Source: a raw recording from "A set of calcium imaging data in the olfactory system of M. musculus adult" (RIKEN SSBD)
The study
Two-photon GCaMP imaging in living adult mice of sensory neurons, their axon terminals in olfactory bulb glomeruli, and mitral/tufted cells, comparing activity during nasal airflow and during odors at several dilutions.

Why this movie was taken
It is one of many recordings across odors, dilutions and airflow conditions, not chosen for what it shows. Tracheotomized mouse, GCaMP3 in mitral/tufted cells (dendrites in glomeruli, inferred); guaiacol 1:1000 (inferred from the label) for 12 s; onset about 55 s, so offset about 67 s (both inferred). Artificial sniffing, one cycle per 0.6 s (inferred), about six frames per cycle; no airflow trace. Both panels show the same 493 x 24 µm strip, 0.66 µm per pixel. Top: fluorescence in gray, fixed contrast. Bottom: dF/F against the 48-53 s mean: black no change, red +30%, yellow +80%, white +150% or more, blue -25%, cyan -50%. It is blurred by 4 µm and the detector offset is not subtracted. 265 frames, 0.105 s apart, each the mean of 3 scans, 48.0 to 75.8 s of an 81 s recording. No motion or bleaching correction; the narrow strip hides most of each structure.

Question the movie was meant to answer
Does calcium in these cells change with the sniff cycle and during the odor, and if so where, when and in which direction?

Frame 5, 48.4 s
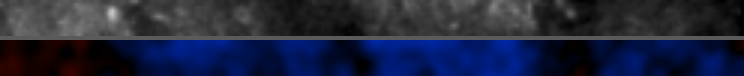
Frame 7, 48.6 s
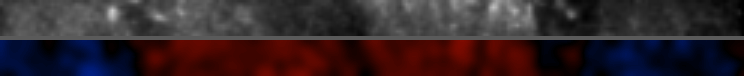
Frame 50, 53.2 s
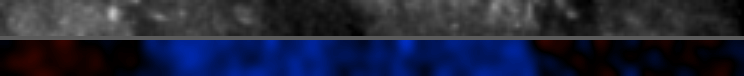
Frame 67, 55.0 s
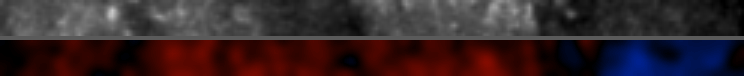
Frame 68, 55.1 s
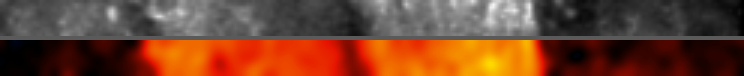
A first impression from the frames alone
The depth of odor suppression seems to follow the map of the pre-odor sniff swing. Seen: a patch in the near half is among the deepest parts of the pre-odor troughs (49.6 s, 53.2 s) and is again among the deepest during suppression (58.3-75.8 s). The suppressed area also nearly matches the area that pulsed before odor. Inference: if suppression is only removal of airflow-driven calcium, each place should lose what airflow had supplied, giving matching maps. Inhibition below rest need not match. This could separate lost drive from active inhibition within the existing recording. Local differences in indicator level or out-of-focus background could also scale both maps.

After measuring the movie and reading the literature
Odor silencing mirrors the pre-odor sniff pulse map
In one field of the mouse smell center, in all four repeats of one odor, the spots whose calcium pulsed most with each puff of clean air also fell furthest when the odor silenced the pulsing, but this match cannot tell whether the odor removed the airflow drive or inhibited the cells.

The decisive test, stopping the airflow in this same field, cannot be run on the available files. What follows describes one stretch in one field, in 4 of 4 repeats of one odor.

The strip crosses several glomeruli, the knots where sensory axons meet mitral/tufted dendrites. In the first stretch (about 120 µm wide) calcium swings by 0.23 dF/F with the artificial sniff, period 0.60 s. Guaiacol excites it for about two seconds; then its level falls below baseline, pulsing nearly disappears, and suppression persists 7-8 s after the inferred offset, while neighbours keep pulsing.

The map match is real. Pre-odor swing predicts late depth pixel by pixel with r = 0.88-0.93 within trials and 0.88 on average across trials; 0 of 328 shifted controls reach it. The near-half patch leads both maps. The colour panel's blur raises the number, but the less-smoothed gray panel still gives 0.80 across trials. Assumed detector offsets and resting brightness do not remove it; movement is under 1 µm and the adjacent gap does not dim.

The inference drawn from it is not established. One spatial pattern carries 96-97% of the variance before odor and late. Anything that turns the whole unit down, missing input or inhibition of the dendrites, would print that pattern. Pure optical gain is not enough: odor excitation, though reproducible (0.96), resembles the swing less (0.47), in 12 of 12 cross-trial pairs. But in the core that resemblance is 0.74, so shared gain matters. A neighbouring glomerulus shows a weaker match between swing and post-odor level (0.60) and the leftmost area none (-0.28), so the match is not automatic.

Depth does not settle it. In 4 of 4 trials the level goes below the pulse trough (about -0.20 against -0.12). A slow indicator pulsed every 0.6 s, however, never reaches rest: the extrapolated no-input floor is -0.19 at a 0.25 s decay and about -0.30 at 0.4 s. Lost drive alone suffices for decay constants above roughly 0.27 s, but the constant was not measured. Recovery is mixed: level and pulse return together in the one trial that recovers far enough, and the recovery map matches well in two of four.

Nearest opened paper: PMC8059884, with suppressed mitral/tufted calcium and falling glutamate, glomerulus by glomerulus. What remains new is the pixel-level comparison in one field. The probable source, Iwata et al. 2017, could not be read.

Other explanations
1. Active inhibition of the whole unit. For: neighbours strongly excited (+1.0 to +1.2), the stretch is excited first, suppression outlasts odor. Against: nothing decisive; it predicts the same map if it acts on the same dendrites. About 0.4 as the immediate cause.
2. Shared optical/indicator gain makes both maps. For: one dominant component, core swing-excitation r 0.74. Against: left part swing-suppression 0.92-0.97 while swing-excitation 0.05-0.38; offset and partial tests; 12 of 12 pairs. Contributes; 0.15 as sole cause.
3. Motion, focus or bleaching. Against: shift at most 0.9 µm, neighbours flat or rising, pulsing itself stops. Slow focus change within the strip cannot be fully excluded. Below 0.03.
4. Shared-baseline coupling. Against: cross-trial r 0.88. Below 0.03.
5. Airflow failure. Against: neighbours keep pulsing at 0.6 s. Below 0.02.
6. Residual excitation explains the weaker early match: correlation of swing with level passes from positive at 55-56.5 s to about -0.9 at 70-72 s.

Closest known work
Nearest opened: PMC8059884: glutamate input and mitral/tufted calcium in the same glomeruli; suppressed calcium often accompanied by glutamate below baseline, read as reduced drive, but some suppression consistent with interglomerular inhibition, and in anesthetized mice more suppression in calcium than glutamate. Same: odor suppression below ongoing activity and the lost-drive idea. Differs: in the passages read, glomerulus-level, no pixel map against the pre-odor sniff swing. That pixel-level comparison, in one field, is all that is left as new.
PMC13116878 (opened, passages): basal calcium map partly sustained by airflow, lower when a nostril is plugged; reports from Iwata 2017 that airflow-responsive mitral dendrites project to 80% of glomeruli. Differs: across glomeruli.
PMC11908152 (opened, passages): excitation and suppression across mitral/tufted glomeruli in awake mice, explained by intra- and interglomerular inhibition. Differs: no sniff-swing map in passages read.
PMC7335155 (opened, passages): mixture antagonism in sensory neurons; inhibitory responses easier to detect in glomeruli than in cell bodies.
PMC3610170 (opened, one passage): mitral/tufted imaging and sniff timing; that passage had nothing on suppression maps.
PMC6597857 (not opened; abstract): artificial-inhalation imaging of cell types.

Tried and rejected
- Whole-strip correlation (0.38-0.41) and edge-inclusive correlation (0.94-0.96) set aside: the first mixes differently responding glomeruli, the second is inflated by the border.
- Uncentred component share (98%) replaced by centred 96-97%; late period alone is only 70-91%, being mostly noise once pulsing stops.
- Baseline coupling, brightness, offset, motion, bleaching and colour-panel blur as sole explanations.
- Depth below trough as proof of inhibition: rejected.
- Upper bound on the decay constant from the falling phase: failed, fit improves monotonically with longer constants.
- Recovery map as independent support: mixed, 2 of 4.
- Airflow-off comparison: not testable.

